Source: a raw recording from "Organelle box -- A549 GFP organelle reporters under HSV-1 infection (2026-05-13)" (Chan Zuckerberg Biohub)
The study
Live A549 human lung adenocarcinoma cells, each well carrying one GFP-tagged organelle marker, are left uninfected or given mCherry-tagged herpes simplex virus 1 (HSV-1) at MOI 3 and imaged on a spinning-disk confocal every 3 h.

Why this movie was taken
It is one of 16 infected fields (well B2) filmed with the GOLGA2 marker; 9 uninfected fields (well A2) are the control. The collection surveys organelles during infection; this field was not chosen for what it shows. Four panels of one field: top left, GFP-GOLGA2 (Golgi apparatus), a maximum projection that may not span the cells' whole depth; top right, label-free phase, one plane; bottom left, viral mCherry, which fills infected cells, one plane; bottom right, Hoechst (DNA), one plane. There are 8 frames, at 0, 3, 6, 9, 12, 15, 18 and 21 h after virus was added; 0.352 µm per pixel. Fluorescence is shown at fixed contrast with gamma 0.7, and the brightest parts can saturate. Bleaching, drift and focus are uncorrected. Cells can move, divide or detach unseen between frames.

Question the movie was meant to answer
Do the Golgi marker, cell shape, viral mCherry signal and nuclear DNA stain change over 21 h after virus is added, and if so when and in which cells?

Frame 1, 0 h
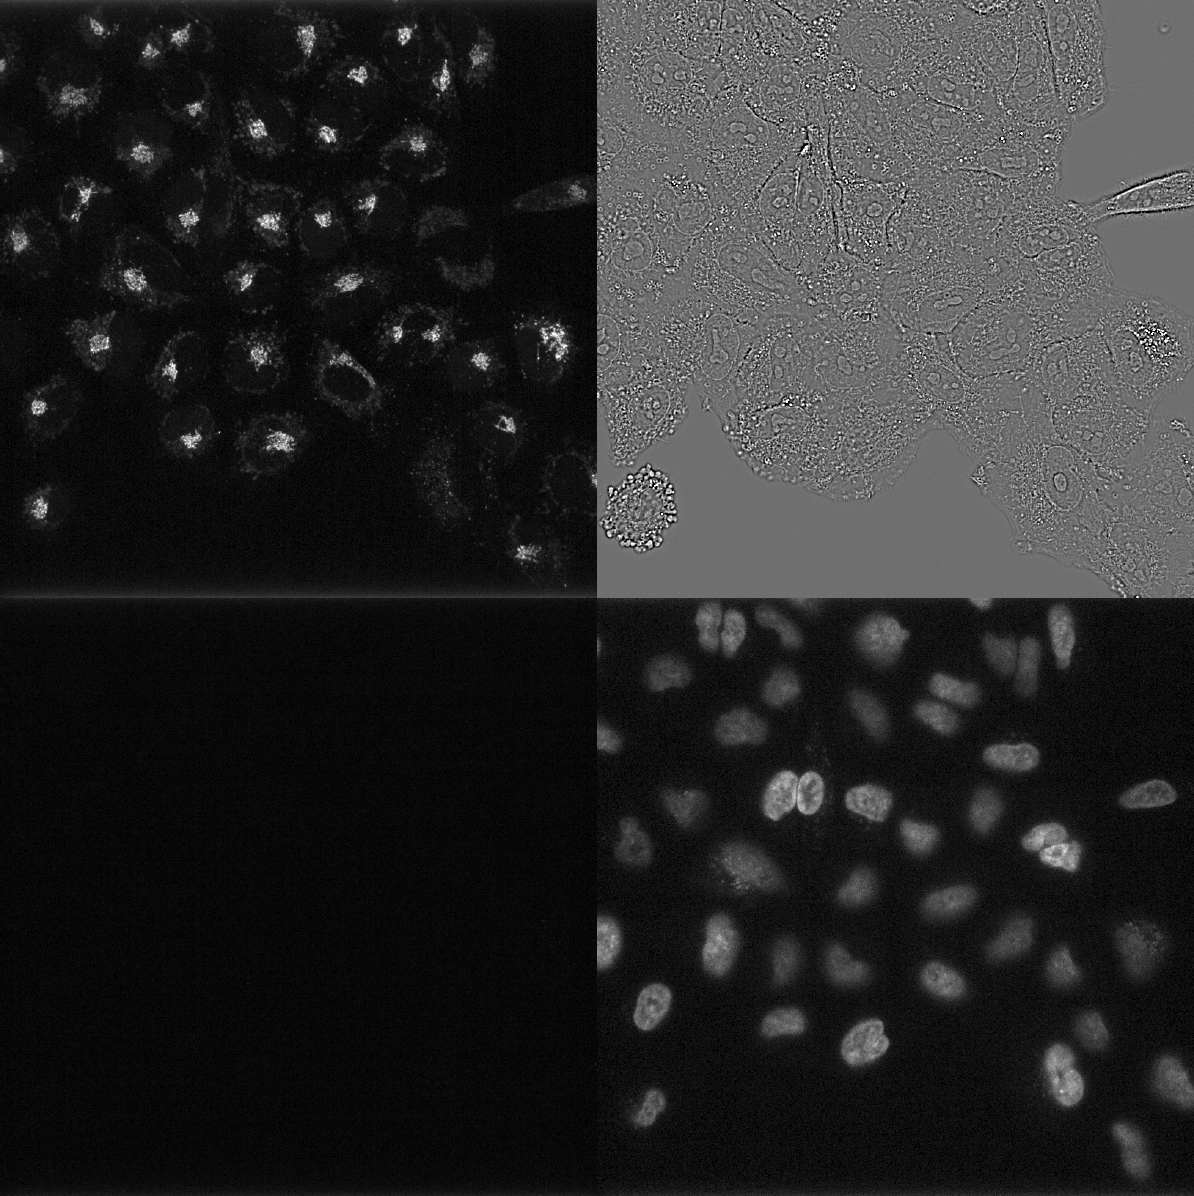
These A549 cells are lung epithelial cells growing as a cohesive, spread sheet, and they are just meeting the virus. GOLGA2 (GM130) is a cis-Golgi matrix protein that helps tether incoming vesicles and link stacks into a ribbon, which microtubules and dynein normally gather near the centrosome. Most cells show that arrangement, with one compact GOLGA2 cluster beside the nucleus.

From other work, HSV-1 delivers its genome to the nucleus, builds replication compartments there that displace host chromatin, and later acquires its envelope from trans-Golgi and endosomal membranes, often as the Golgi breaks up. The experiment asks whether and when these cells follow that course.

For now there is no detectable viral mCherry, as expected before viral genes have been expressed; it does not tell us which cells have taken up virus. Nuclei are mostly smooth ovals, with nucleoli visible in phase and Hoechst spread through the nucleus; differences in brightness partly reflect focus in a single plane.

The starting population is not uniform. A few cells have faint, scattered or perinuclear GOLGA2, a granule-rich cell has a looser Golgi, and a rounded, blebbing cell sits apart from the sheet. These differences precede any viral expression, so they cannot later be credited to infection.

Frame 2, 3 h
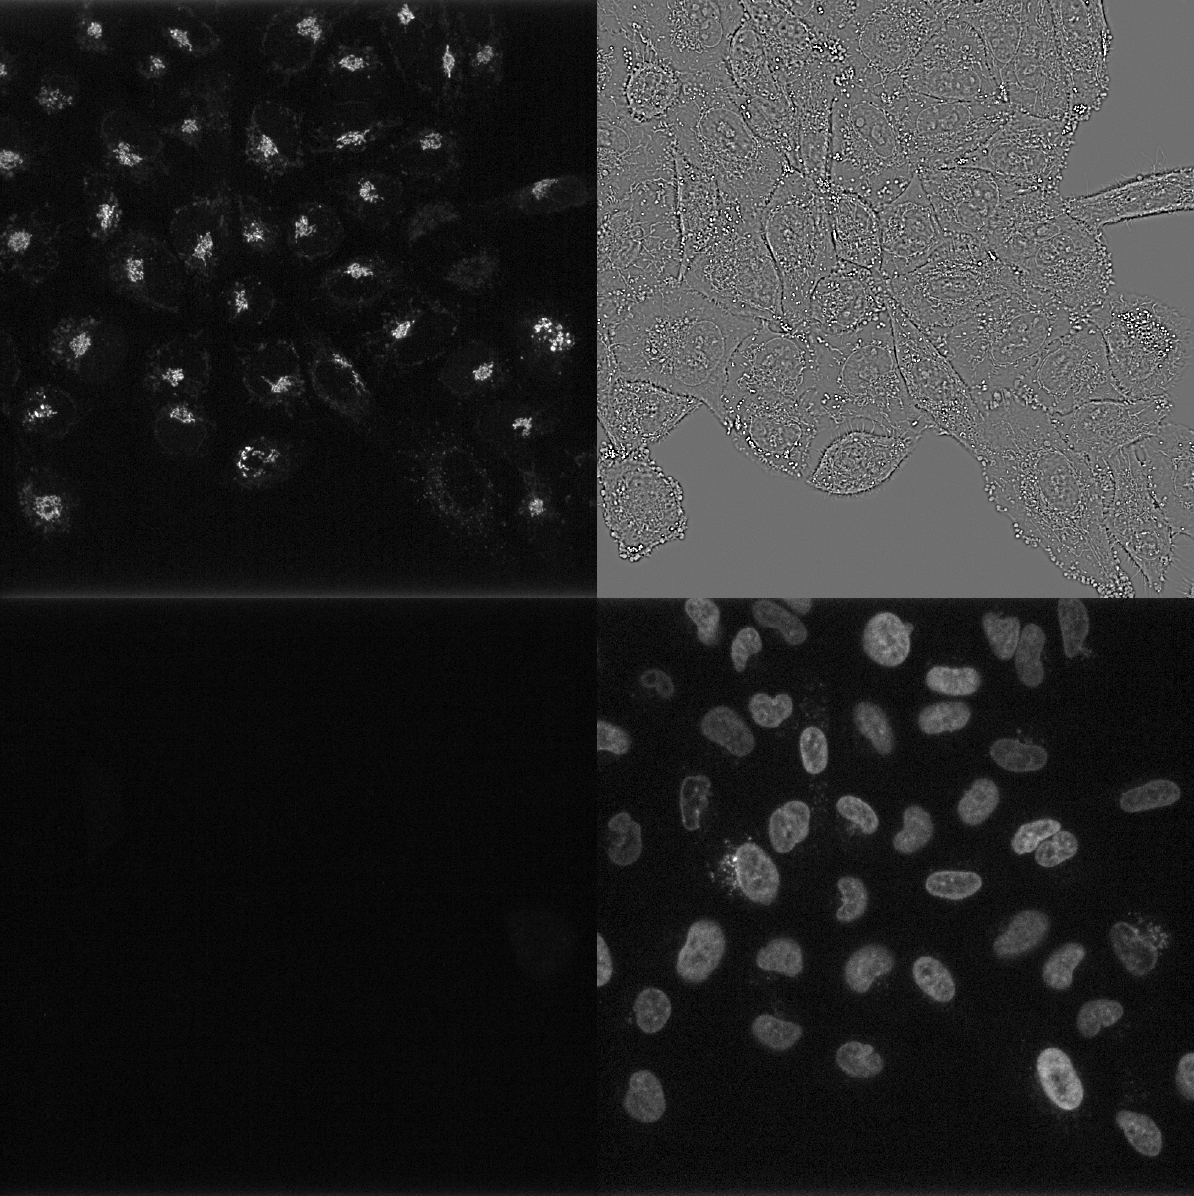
Viral gene expression is just becoming detectable. Very faint mCherry fills the granule-rich cell, and a trace may be present in one cell on the opposite side of the sheet; the rest remain dark, which does not mean uninfected. The granule-rich cell's loose Golgi has now become coarse, separate GOLGA2 blobs, so infection may be adding to its earlier abnormality. Both cells have a dim nuclear interior with a Hoechst rim, consistent with early chromatin displacement, but most nuclei look sharper at this focus, so this is tentative.

Elsewhere GOLGA2 is mostly still a compact cluster beside the nucleus. One cell at the sheet's lower edge has pulled in its broad lamella and thickened while its Golgi opened into a clumpy ring. Without mCherry, this could be early infection or ordinary edge remodelling.

The blebbing cell was not dying: it has respread against the sheet, with a larger, oval nucleus.

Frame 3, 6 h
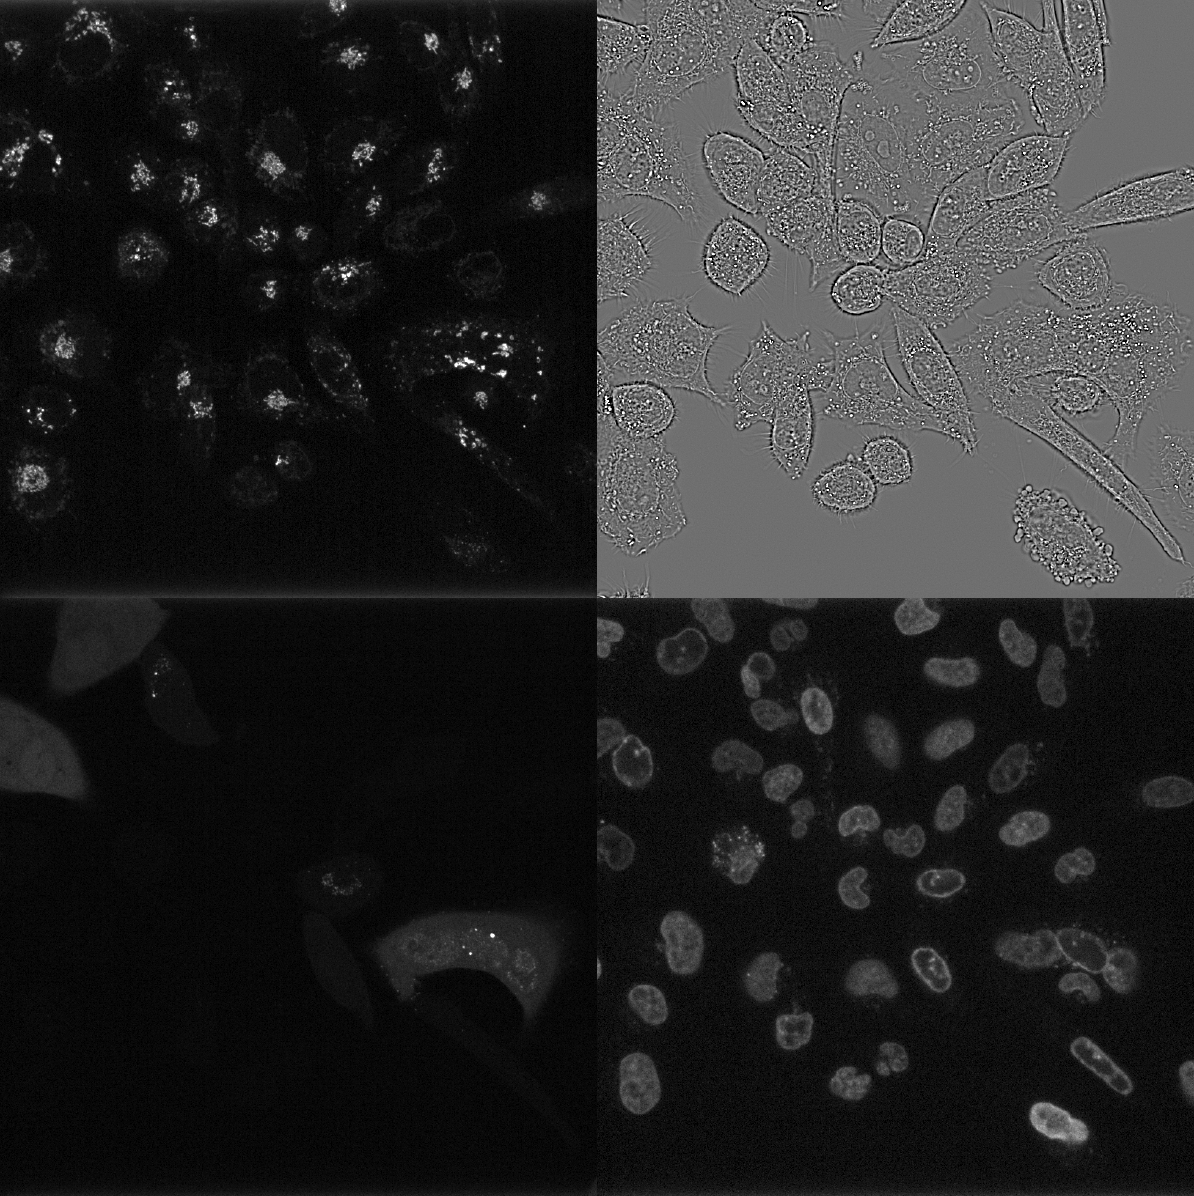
Infection has moved into clear viral expression in a minority of cells, and the sheet is losing cohesion. mCherry is above background over about 10 of 44 nuclei: it fills two cells at one edge and a broad crescent-shaped body where the granule-rich cell was, with weaker signal in several others. Many of these cells now have Hoechst confined to a nuclear rim and a few spots, strengthening the earlier hint that replication compartments are displacing chromatin.

The crescent appears to hold three nuclei in continuous mCherry-filled cytoplasm, yet only the middle one is clearly rimmed. The granule-rich cell has therefore probably fused with less advanced neighbours. Fusion by viral glycoproteins is known for some HSV-1 strains, though tight overlap is possible.

GOLGA2 is scattered there as coarse fragments and has opened into coarse pieces in the two edge cells, while a rounded mCherry-negative cell beneath the crescent keeps a compact Golgi. Another rounded cell, barely above background in mCherry, has already lost the compact Golgi it had at 3 h, so breakup can come before clear reporter signal.

Retraction is more widespread than mCherry: cells round up, trail retraction fibres and acquire indented nuclei, and one low-GOLGA2 cell has contracted and blebbed. Two uninfected fields filmed the same way stay spread, so imaging stress is unlikely; infection below detection or loss of neighbour tension remain possible.

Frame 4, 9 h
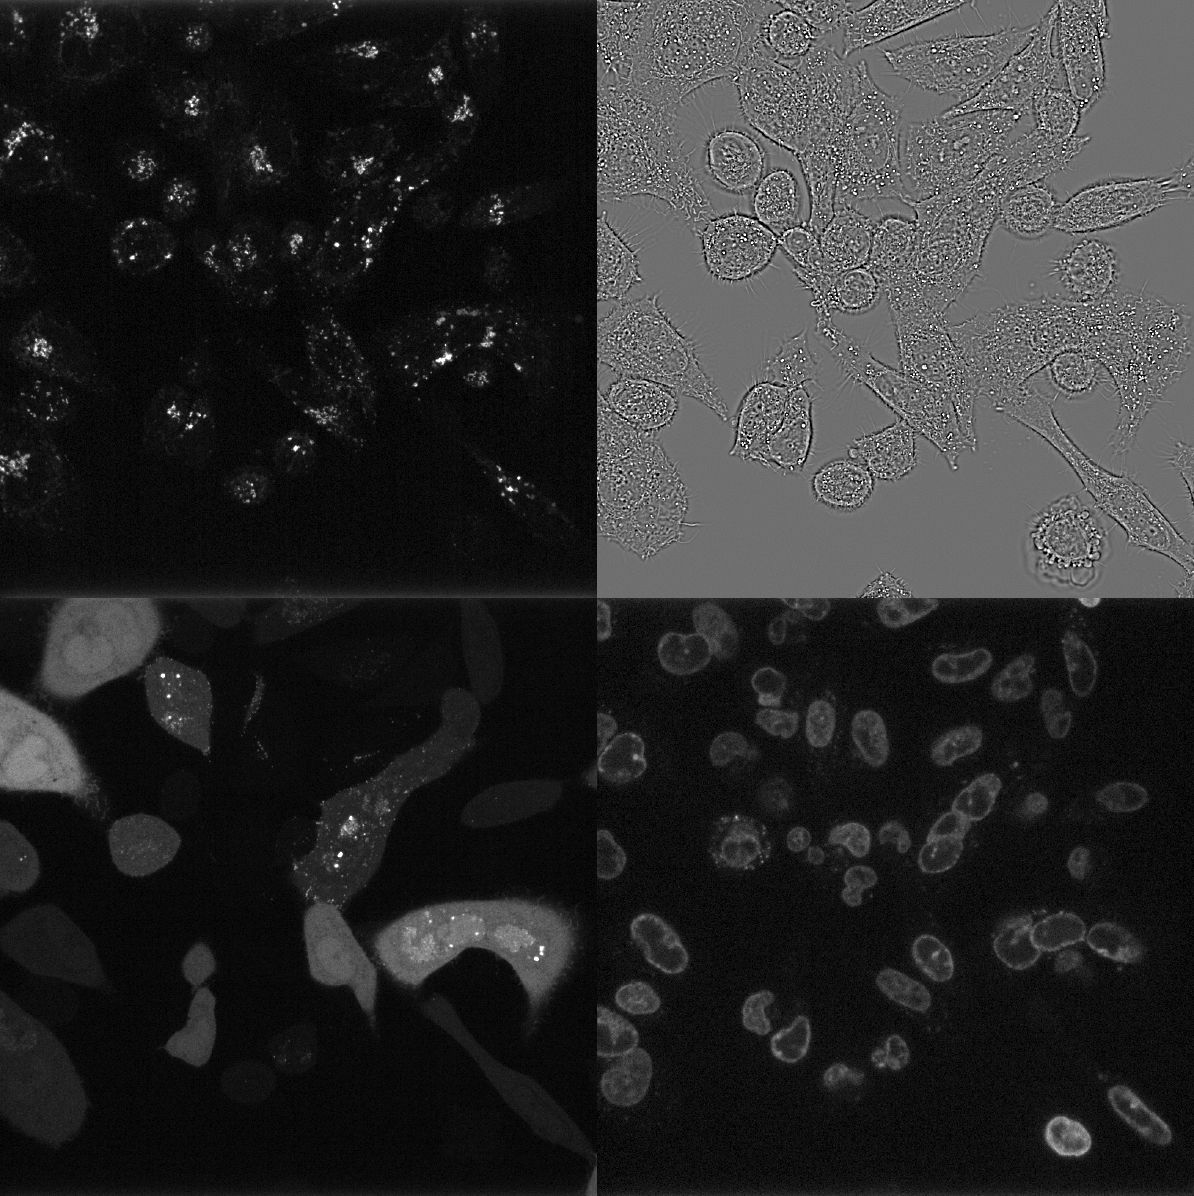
Viral expression has spread from a minority to about two-thirds of the cells (about 30 of 45 nuclei, many still faint) and intensified in the first ones. At MOI 3 this is probably mostly staggered progress of the initial infections, though spread between cells is possible, and mCherry spots line the margins of some neighbours that are otherwise dark. Golgi breakup roughly tracks expression: the rounded cell whose Golgi had already come apart at 6 h now fills with mCherry and carries separate GOLGA2 spots, while a spread, weakly positive cell keeps a cluster. Golgi ribbons are probably losing their links as infection disrupts microtubules, which viral ICP0 can dismantle (PMC2882321), and membrane traffic.

A second continuous mCherry body now encloses about three aligned nuclei amid scattered GOLGA2, and the outlines that divided cells here at 6 h have mostly gone, strengthening the case for fusion. A rounded knob at its end has nearly the same mCherry level but keeps an unrimmed nucleus and a compact Golgi, as expected of a cell joining late. Spots near the body's nuclei may be viral products or particles, but the tagged protein is unknown. The crescent's nuclei are now all rimmed with Hoechst, consistent with expanding replication compartments.

The blebbing, low-GOLGA2 cell has contracted further, and mCherry is just detectable in it. Its nucleus is smaller but intact and no brighter than before, so contraction does not show that it is dying.

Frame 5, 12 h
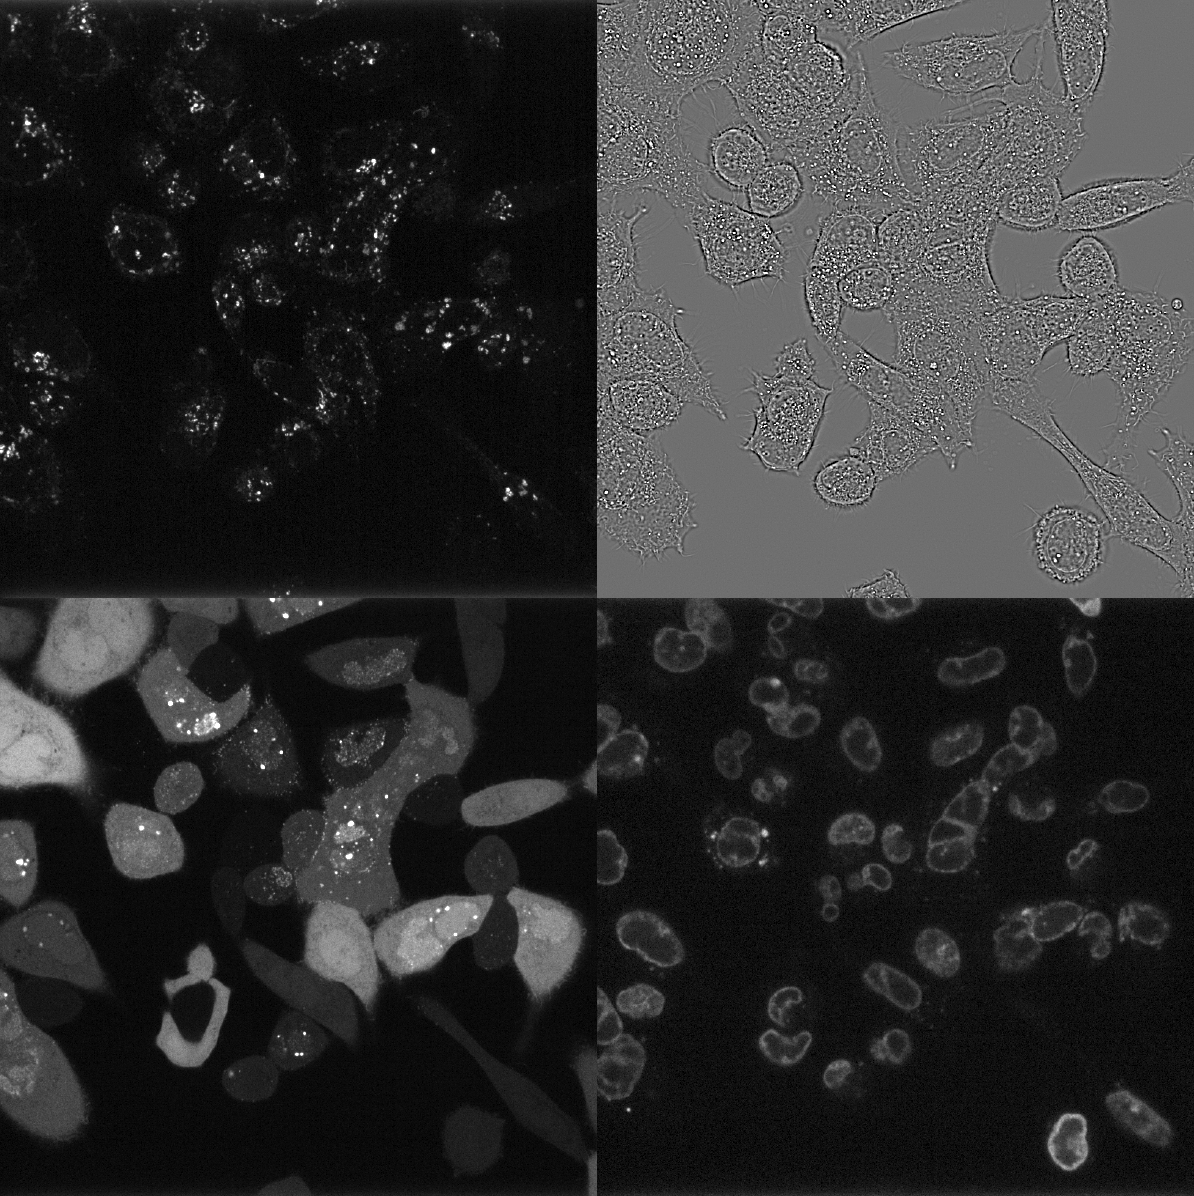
Infection has now reached visible viral expression in nearly every cell (38 of 40 nuclei, some faint), and the Golgi is dispersing with it. Of three neighbours with compact GOLGA2 and little or no mCherry at 9 h, two now have scattered GOLGA2 spots alongside new mCherry. The third still holds a GOLGA2 cluster although granular mCherry fills much of its nucleus, so nuclear accumulation need not wait for full Golgi breakup. Granular signal over two of these nuclei suggests viral protein gathering in replication or assembly compartments, though the tagged protein is unknown.

The second fused body has widened, and its row of nuclei has grown from about three to five. The knob's nucleus has joined the row, and a dark neighbour that lay beside the knob at 9 h has disappeared as a separate cell. Both had compact Golgis, now replaced by scattered GOLGA2, so the body has probably recruited them.

Contact alone does not ensure fusion: one mCherry-rich cell wraps around a dark cell and both nuclei are indented. A dim cell likewise interrupts the crescent, whose two arms keep matching mCherry; it may have separated or be joined out of this plane.

Rounding is partly reversible, since some infected cells have respread. The blebbing cell has clearer mCherry and fewer blebs, so it is infected and has survived its contraction so far.

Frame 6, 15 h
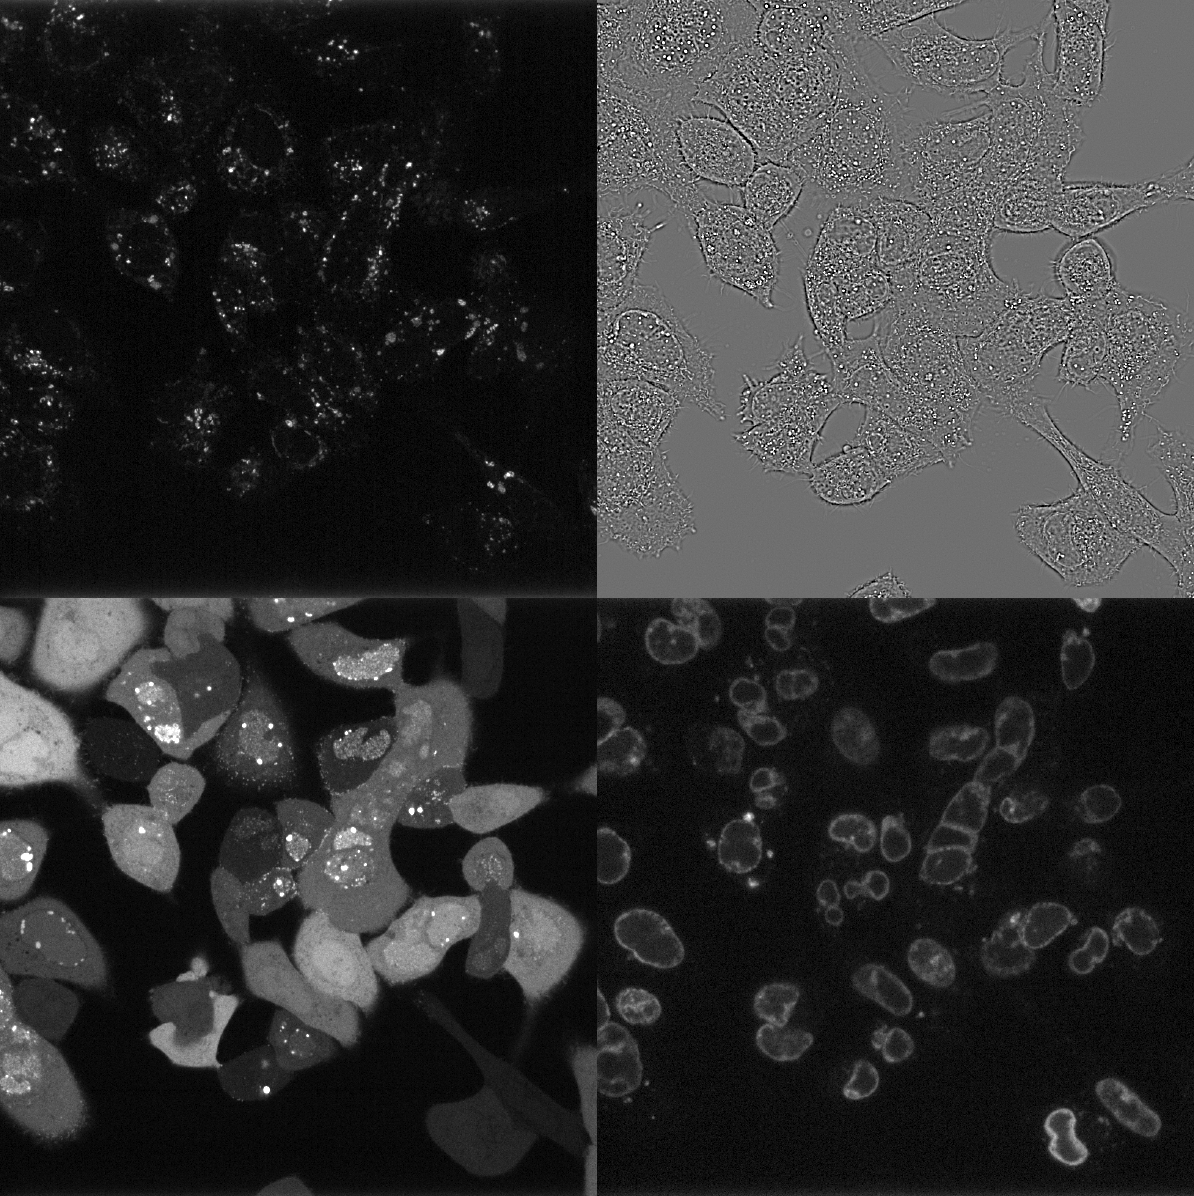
Infection has now reached the last cells, so that every nucleus in view carries mCherry, faintly in a few, while those already expressing viral genes are moving into heavier nuclear accumulation. Two dark cells partly enclosed by mCherry-rich neighbours have switched to moderate mCherry, yet each keeps a sharp border and only about a third to a half of its neighbour's brightness. Their cytoplasms are therefore probably still separate; delayed primary infection or cell-to-cell spread could explain the signal, which favours neither. The fused body still has about five aligned nuclei, and positive cells touch it without visibly merging, so its growth has slowed.

In several cells, granular mCherry over the nucleus has brightened and gained large spots, and one nucleus has spots along its rim. Viral protein is probably building up in replication or assembly compartments.

GOLGA2 is mostly finer and dimmer, consistent with further Golgi fragmentation. Bleaching may contribute to the dimming, but uninfected fields on the same schedule keep large perinuclear Golgis. The formerly blebbing cell has respread with a bilobed nucleus, weak mCherry and scattered GOLGA2, so its contraction was reversible.

